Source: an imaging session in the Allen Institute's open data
# One grating, a ring of responses: stripe position and a post-flash rebound in mouse visual cortex

Flash the same horizontal stripes at this mouse a thousand times and its primary visual cortex answers with much the same set of neurons. Flash the same vertical stripes and the answer wanders. One group of cells responds for many seconds, then falls silent as another takes over. The wandering is orderly: the patterns lie on a closed ring, and the population travels round it in sudden jumps and slow drifts.

The likeliest explanation is that the neurons are very exact. Most of the strongly driven cells care where the light and dark bars fall on the retina, and a head-fixed mouse moves its eyes mainly sideways. That shifts vertical stripes and leaves horizontal ones alone. Eye position was not available for this session, so this is an inference, but several separate observations support it.

The session held a second surprise. After the stripes vanish, the whole column pauses and then rebounds. In a still mouse, average activity during this rebound, on a blank screen, exceeds that during the grating itself.

## The circuit and the task

Primary visual cortex (V1) receives thalamic input chiefly in layer 4 and passes it up to layers 2 and 3. Many of its neurons prefer one orientation. Simple cells also need the bars in a particular position, called spatial phase, because they have separate zones excited by light and by dark. Complex cells respond regardless of phase.

The animal was a four-month-old male expressing the fast calcium indicator jGCaMP8s, concentrated in cell bodies, in excitatory and inhibitory neurons alike. Two-photon imaging followed 1,630 cells for an hour in eight planes of one column, 400 µm wide. The planes ran from 41 to 323 µm deep, from layer 1 to roughly the top of layer 4. Activity is given as percentage change in fluorescence (ΔF/F).

The mouse, head-fixed on a wheel, was at an early stage of learning to detect changes. A static grating appeared for 250 ms every 750 ms, 4,800 times in all. It repeated for a run of typically 14 flashes, then turned by 90°, and a prompt lick earned water. There were two vertical and two horizontal gratings, going by the usual convention for their recorded angles. The two in each pair were "twins", the same image rotated by 180°, which can differ only in where the bars lie.

For the first 38 minutes the mouse caught 48 of 59 changes, but it was impulsive, also licking after a quarter to a third of comparable repeats. After minute 48 it caught only 4 of 65. It fidgeted often and walked, faster than 3 cm/s, during just 4% of flashes.

## 1. Vertical gratings evoke a ring of patterns

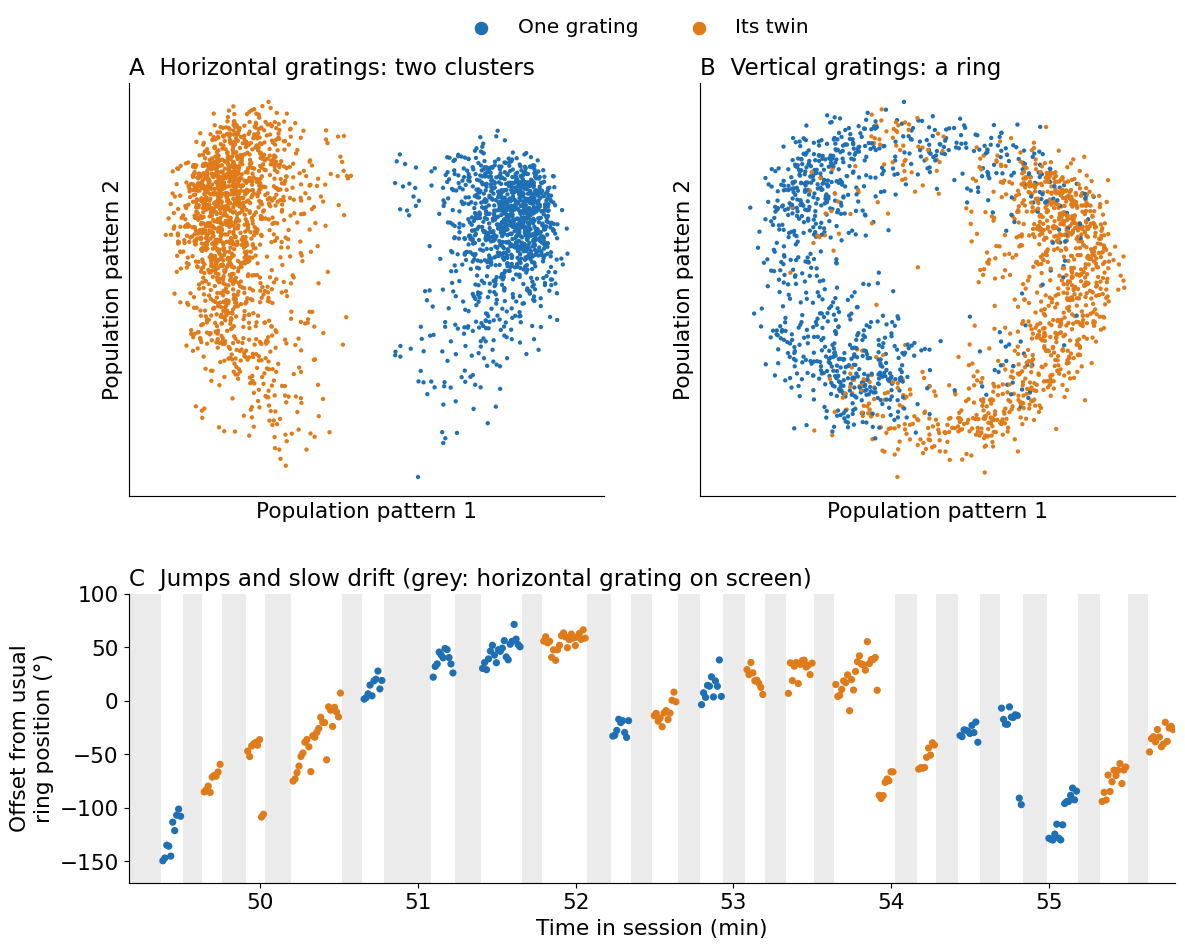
Each dot in the upper panels is the response to one flash, placed so that similar patterns of active cells lie close together. The horizontal twins formed two separate clusters. None of 2,601 repeated flashes fell on the wrong side of the gap. The vertical twins formed a ring. Their average positions were almost exactly opposite, 177° apart (degrees round the ring, not of gaze), but each spread widely, and 14% of 2,009 flashes landed nearer the other twin's usual place.

Ring position was shared across depth. Two sets of cells in alternate imaging planes agreed on it to a median of 11° on single flashes, against 66° when their timing was mismatched. Shifting each cell's responses separately in time collapsed the ring into two clusters. Subtracting all of the surrounding background fluorescence changed the position by only 5°. Wheel speed explained less than 4% of the wandering, and the focus drifted by less than 3 µm in the hour.

The population usually moved about 7° round the ring from one flash to the next. On 74 occasions it jumped by more than 45°, typically 115°, about once per 19 seconds of vertical stripes. Of these jumps, 59 went the same way. Between them the population crept back the other way, at an average 1.5° per second. The lower panel shows a particularly clear stretch of this sawtooth.

Jumps went with body movement. One occurred in 399 flashes preceded by a still wheel, and 31 in 336 preceded by brisk wheel movement. The displacement also outlasted the stimulus. After an intervening run of horizontal stripes, the population resumed a median 27° from its previous offset, against 62° by chance, and it did so even when the other twin came back.

Other work shows that head-fixed mice make occasional rapid eye movements of 10–20°, mainly horizontal and tied to attempted head turns (Meyer, O'Keefe and Poort, 2020, Current Biology). Such saccades, each followed by a slow return of the eye, would produce this sawtooth. The path would close into a ring because a grating shifted by one full cycle is the same grating. A slowly changing state within the cortex remains possible, but it would have to single out one orientation and also explain the next finding.

## 2. Most driven cells behave as simple cells

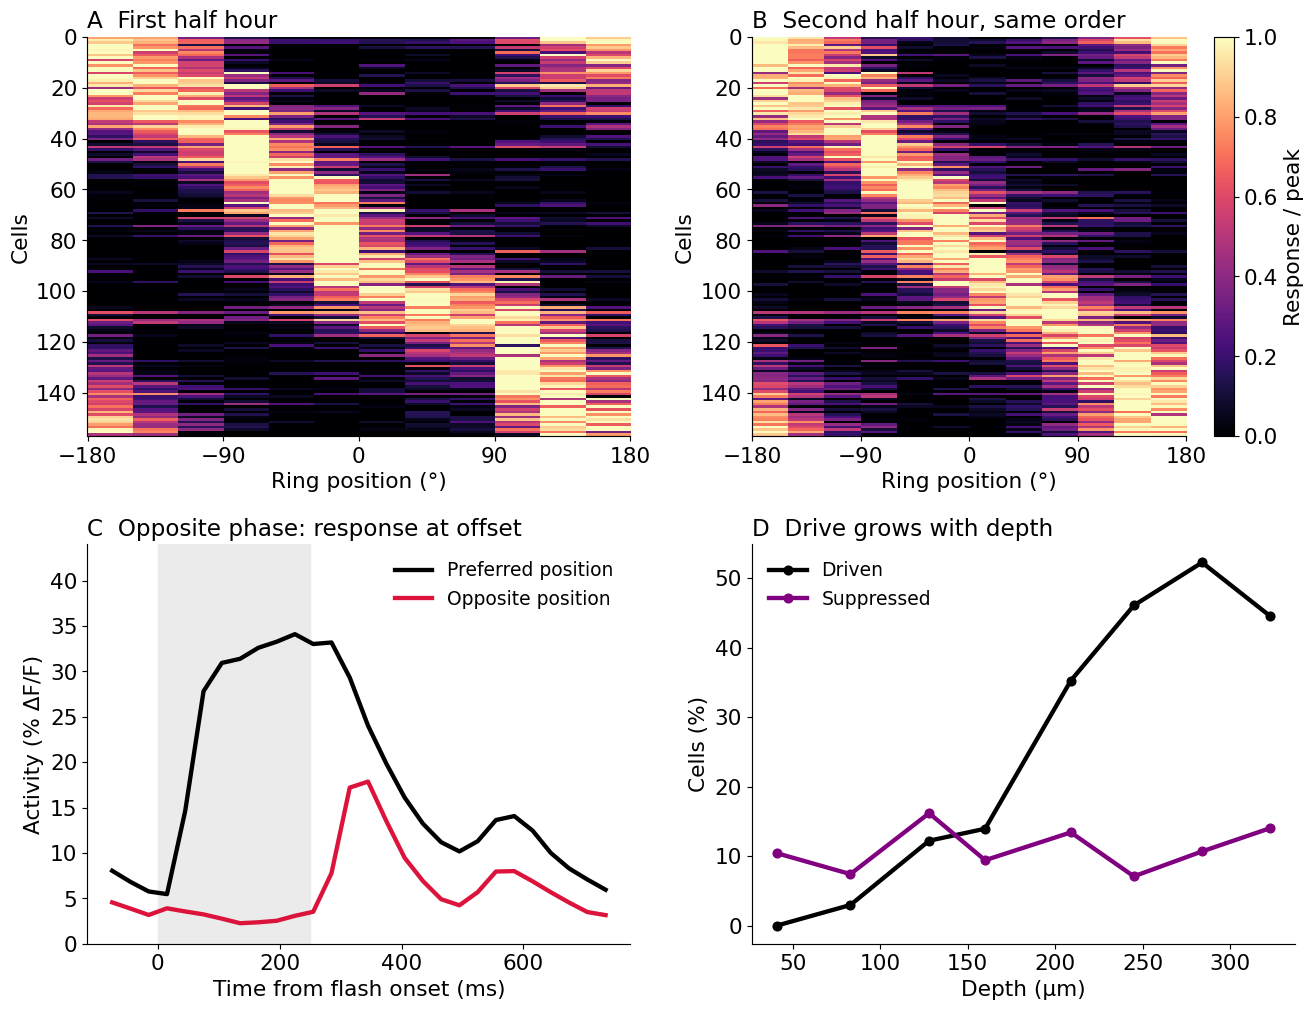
About half of all cells showed some reliable rise to a grating, and 456 (28%) were clearly driven, meaning that repeats of at least one grating reliably raised their activity by more than 5%. Of these, 241 preferred vertical and 215 horizontal. They were concentrated at depth (panel D): none of the 48 cells in layer 1, 13% at 128–160 µm, and 47% at 245–323 µm. That fits the approach to the thalamic input layer, although quiet cells are also harder to detect in deep planes.

Orientation alone was rarely enough to drive them. Among horizontal cells, 90% gave less than half their best response to the twin, and the median cell gave none. Vertical cells seemed more tolerant, with only 64% this selective. But that tolerance was largely an effect of the wandering. With flashes sorted by ring position, taken from cells in other planes, 93% gave less than half their best response on the opposite side of the ring.

For the median vertical cell, knowing which twin was on the screen predicted 2% of the flash-to-flash variation in its response to vertical stripes. Knowing the ring position predicted 17%, both measured on held-out runs. Part of what looks like noise in these cells is therefore a faithful response to a variable that all of them share.

The timing of responses gives separate evidence that the ring is spatial phase. For a simple cell, removing a dark bar resembles adding a light one. A cell should therefore respond to the appearance of its preferred phase and to the disappearance of the opposite phase. Many did so (panel C). Of 157 cells well tuned to the ring, 55% rose by more than 5% just after a grating at their opposite position vanished, having stayed quiet on average while it was visible. Likewise, 37% of horizontal cells responded to the disappearance of their favourite's twin, against 4% for the vertical gratings. The probable mechanism is the classical one of adjacent zones fed by light-preferring and dark-preferring thalamic inputs.

## 3. Each cell keeps its place

The population wandered, but individual tuning held still. The preferred positions of the 157 ring-tuned cells covered the whole circle. Between the first and second half hour they shifted by a median of 6°, and none shifted by 45° (panels A and B). Cells within 30 µm of each other across the cortical surface were slightly alike, 77° apart on average against 90° by chance, perhaps through shared light. Beyond that distance preferences were unrelated, so this small patch of cortex contained detectors for every phase, intermingled.

Those cells were picked for good tuning, which favours stability. A fairer sample is the 417 cells driven in the first half hour. Of these, 93% preferred the same orientation in the second half, and about 82% the same one of the four gratings, with vertical and horizontal cells alike. Preferences thus survived the mouse's loss of interest in the task, as expected if they are set by the wiring of each cell's inputs.

## 4. The column pauses and rebounds after each flash

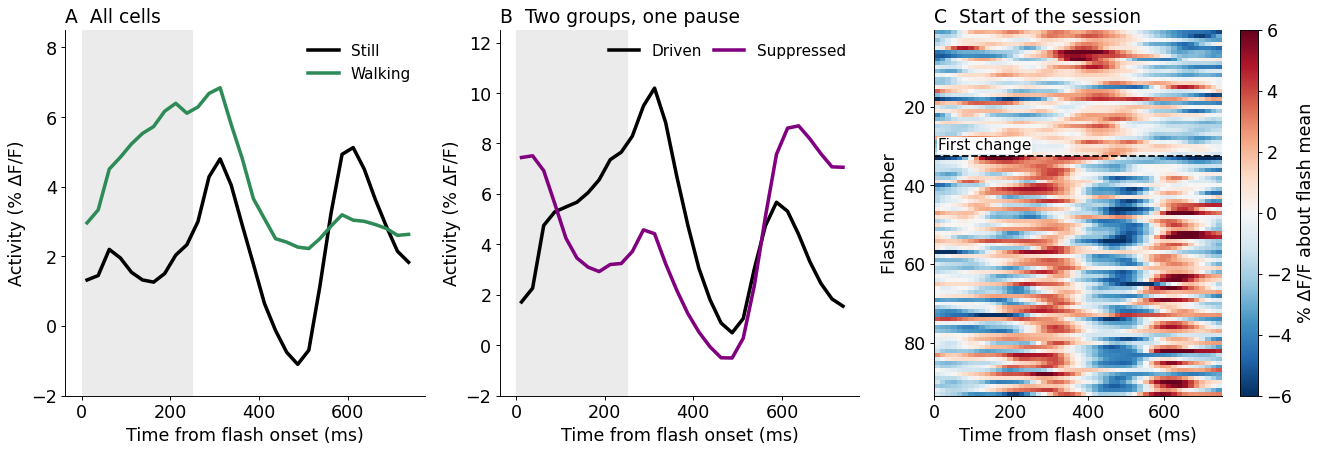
When the mouse was still, average activity rose only modestly during a repeated grating (panel A, where shading marks the flash). It peaked at about 305 ms, just after the grating vanished, fell to its lowest point at 495 ms, and rebounded to a second peak at 605 ms. The climb from pause to rebound, each taken over about 100 ms, averaged 5.1% across all cells, and it was present on 96% of 971 still, lick-free flashes. Even so, the rebound only brought the column back to about its level during the brief grey periods before and after the task, 4.5–4.7%. For most of each cycle, average activity lay below that level.

This event was much more widespread than the visual response. It was reliable in 81% of cells, and in none when flash times were jittered. Some of that could be light from neighbouring cells, but 51% still showed it after the entire local background was subtracted. It followed all four gratings, the horizontal ones more strongly than the vertical, 5.6% against 4.0%. It grew with depth, from about 2% in the top two planes to 8% in the deepest two, although the background glow had the same gradient and may inflate it.

Walking nearly abolished the rebound, leaving 0.7%, even though it strengthened responses to the preferred grating from 10% to 13%. The rebound was also small after a change of grating, 1.6%, largely because the mouse then moved. It did not mark disengagement. On still flashes it measured 5.5% while the mouse was working and 4.7% after it had given up.

Oddly, it was missing at the start, when activity instead peaked at 400–500 ms, where the pause would later be (panel C). Only 2 of the first 32 flashes were followed by a rebound. Then came the first change and the first drop of water, and 28 of the next 32 flashes had one. The opening grating evoked a normal rebound later on. This switch happened only once, so reward, elapsed time and a settling of arousal cannot be separated.

The 300 ms between peaks corresponds to about 3.3 cycles per second. Electrical recordings in mouse V1 have found visually evoked rhythms of 3–5 Hz that reduce responsiveness (Einstein and colleagues, 2017, Journal of Neuroscience). Related rhythms near 5 Hz emerge as a stimulus becomes familiar and are larger in immobile mice, though unlike this rebound they stay strong during movement (Gao, Lim and Chubykin, 2021, Journal of Neuroscience, and work discussed there). The pause and rebound may be one cycle of such a rhythm, cut short by the next flash. My guess is that the burst at stimulus offset recruits inhibition in cortex or thalamus, and that cells fire together on release from it.

## 5. Much apparent suppression is the end of a rebound

A group of 186 cells (11%) reliably lost more than 2% in activity during at least one grating and was excited by none. Their average activity fell from 7.4% just before a flash to 4.0% during it. Unlike driven cells, they were about equally common at every depth, at 7–16%.

Their time course over all repeats shows where the high starting level came from (panel B). These cells rebounded by 8.1%, against 3.4% for driven cells, and remained active until the next flash arrived. That contrast is partly built in, since a cell that rebounds starts the next flash high and so more easily counts as suppressed. The two groups took turns, one active during the grating and the other late in the blank, while both shared the pause.

It would be too simple to call all these cells inhibited by the stimulus. The median cell fell by 4.1% when the column had just rebounded strongly, but by only 1.1% when it had not rebounded. Only 54–61% were less active during flashes than during the grey periods before and after the task, little more than half. Some probably were inhibited, since the group averaged 7–10% on the grey screen, well above its level during a flash. Layer 1, whose neurons are known to be inhibitory, showed a similar but much weaker time course, and 71% of its cells rebounded although none was clearly driven. The identity of the deeper suppressed cells is unknown.

## 6. The cortex responds to a jump, but the mouse rarely licks

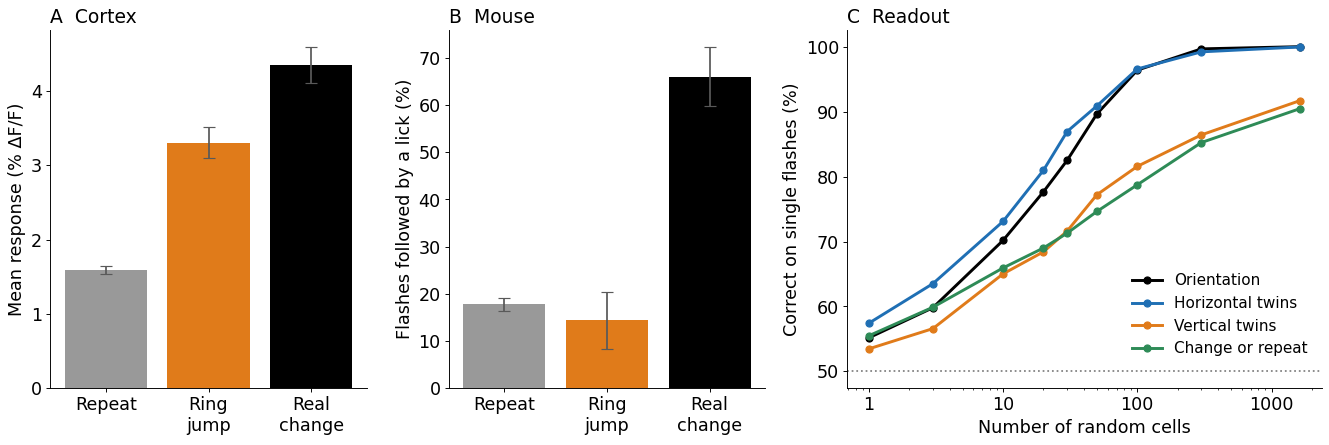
A real change enlarged the response, even when the mouse kept still. Driven cells rose by 24% on the first flash of their preferred grating, 13% on the second and still 11% after thirty repeats. Most of the adaptation was therefore complete after a single flash. Across the column, 23% of cells responded reliably more to changes than to repeats, some perhaps because the mouse was about to lick, and only one cell responded less.

If this enhancement arises because a change reaches unadapted cells, a jump round the ring should mimic it. It partly did (panel A, vertical gratings only). The average response of all cells was 1.6% to an ordinary repeat, 3.3% at a jump and 4.4% at a real change. Repeats with matched wheel movement gave only 1.8%. However, the response was already raised to 2.4% on the flash before a jump, so arousal probably contributes alongside the recruitment of fresh cells.

The mouse did not treat jumps as changes (panel B). Before it gave up, and when not already licking, it licked after 39 of 59 changes to vertical (66%). It licked after only 5 of 35 jumps (14%), no more often than after ordinary vertical repeats (18%). Movement itself made licking less likely, but real changes that came while the wheel was moving still drew a lick 26 times in 42. The sample is small and the surge at a jump was weaker, but a new set of active V1 cells seems not to be enough to trigger a lick. Downstream circuits might pool over phase and compare only orientation. They might also discount visual changes that accompany the animal's own movements.

## 7. Fifty cells report orientation, whether or not the mouse acts

On held-out single flashes, 10 randomly chosen cells identified the orientation 70% of the time, 50 cells 90%, and 300 cells more than 99% (panel C, where chance is 50%). The horizontal twins, a distinction the task never asked for, were just as easy to tell apart. The vertical twins were harder, at 82% with 100 cells and 92% with all of them. Errors were concentrated on flashes when the population had strayed to the far side of the ring. Extra cells help less against such errors, because they all shift together.

Telling a change from a repeat took more cells, reaching 79% with 100 and about 90% with all. Walking could be told from stillness 79% of the time with 30 cells.

The mouse's failures were not failures to represent the grating. The full population gave the correct new orientation on all 82 hits and all 98 misses. Driven cells responded somewhat more on hits, 25% against 22%, but most misses came late in the hour. In the ten minutes when hits and misses were intermixed, both responses were 23%, and the population did not predict the choice better than chance once the grating shown was allowed for. A weak choice signal could have escaped notice in those 56 trials. Whatever made the mouse stop working, perhaps satiety, this patch of cortex went on reporting the orientation.

## What this column does

In this one mouse, early in training, upper V1 carried two kinds of activity. A stable minority of cells, mostly deep, strongly reported the orientation and position of the stripes, apparently in the coordinates of a moving eye. A much larger population joined a pause and rebound that depended on the animal's stillness more than on which grating it had seen. Every rewarded change was a change of orientation. The mouse licked to these and seldom to apparent shifts of position, although the cells that responded most strongly here kept the two bound together.

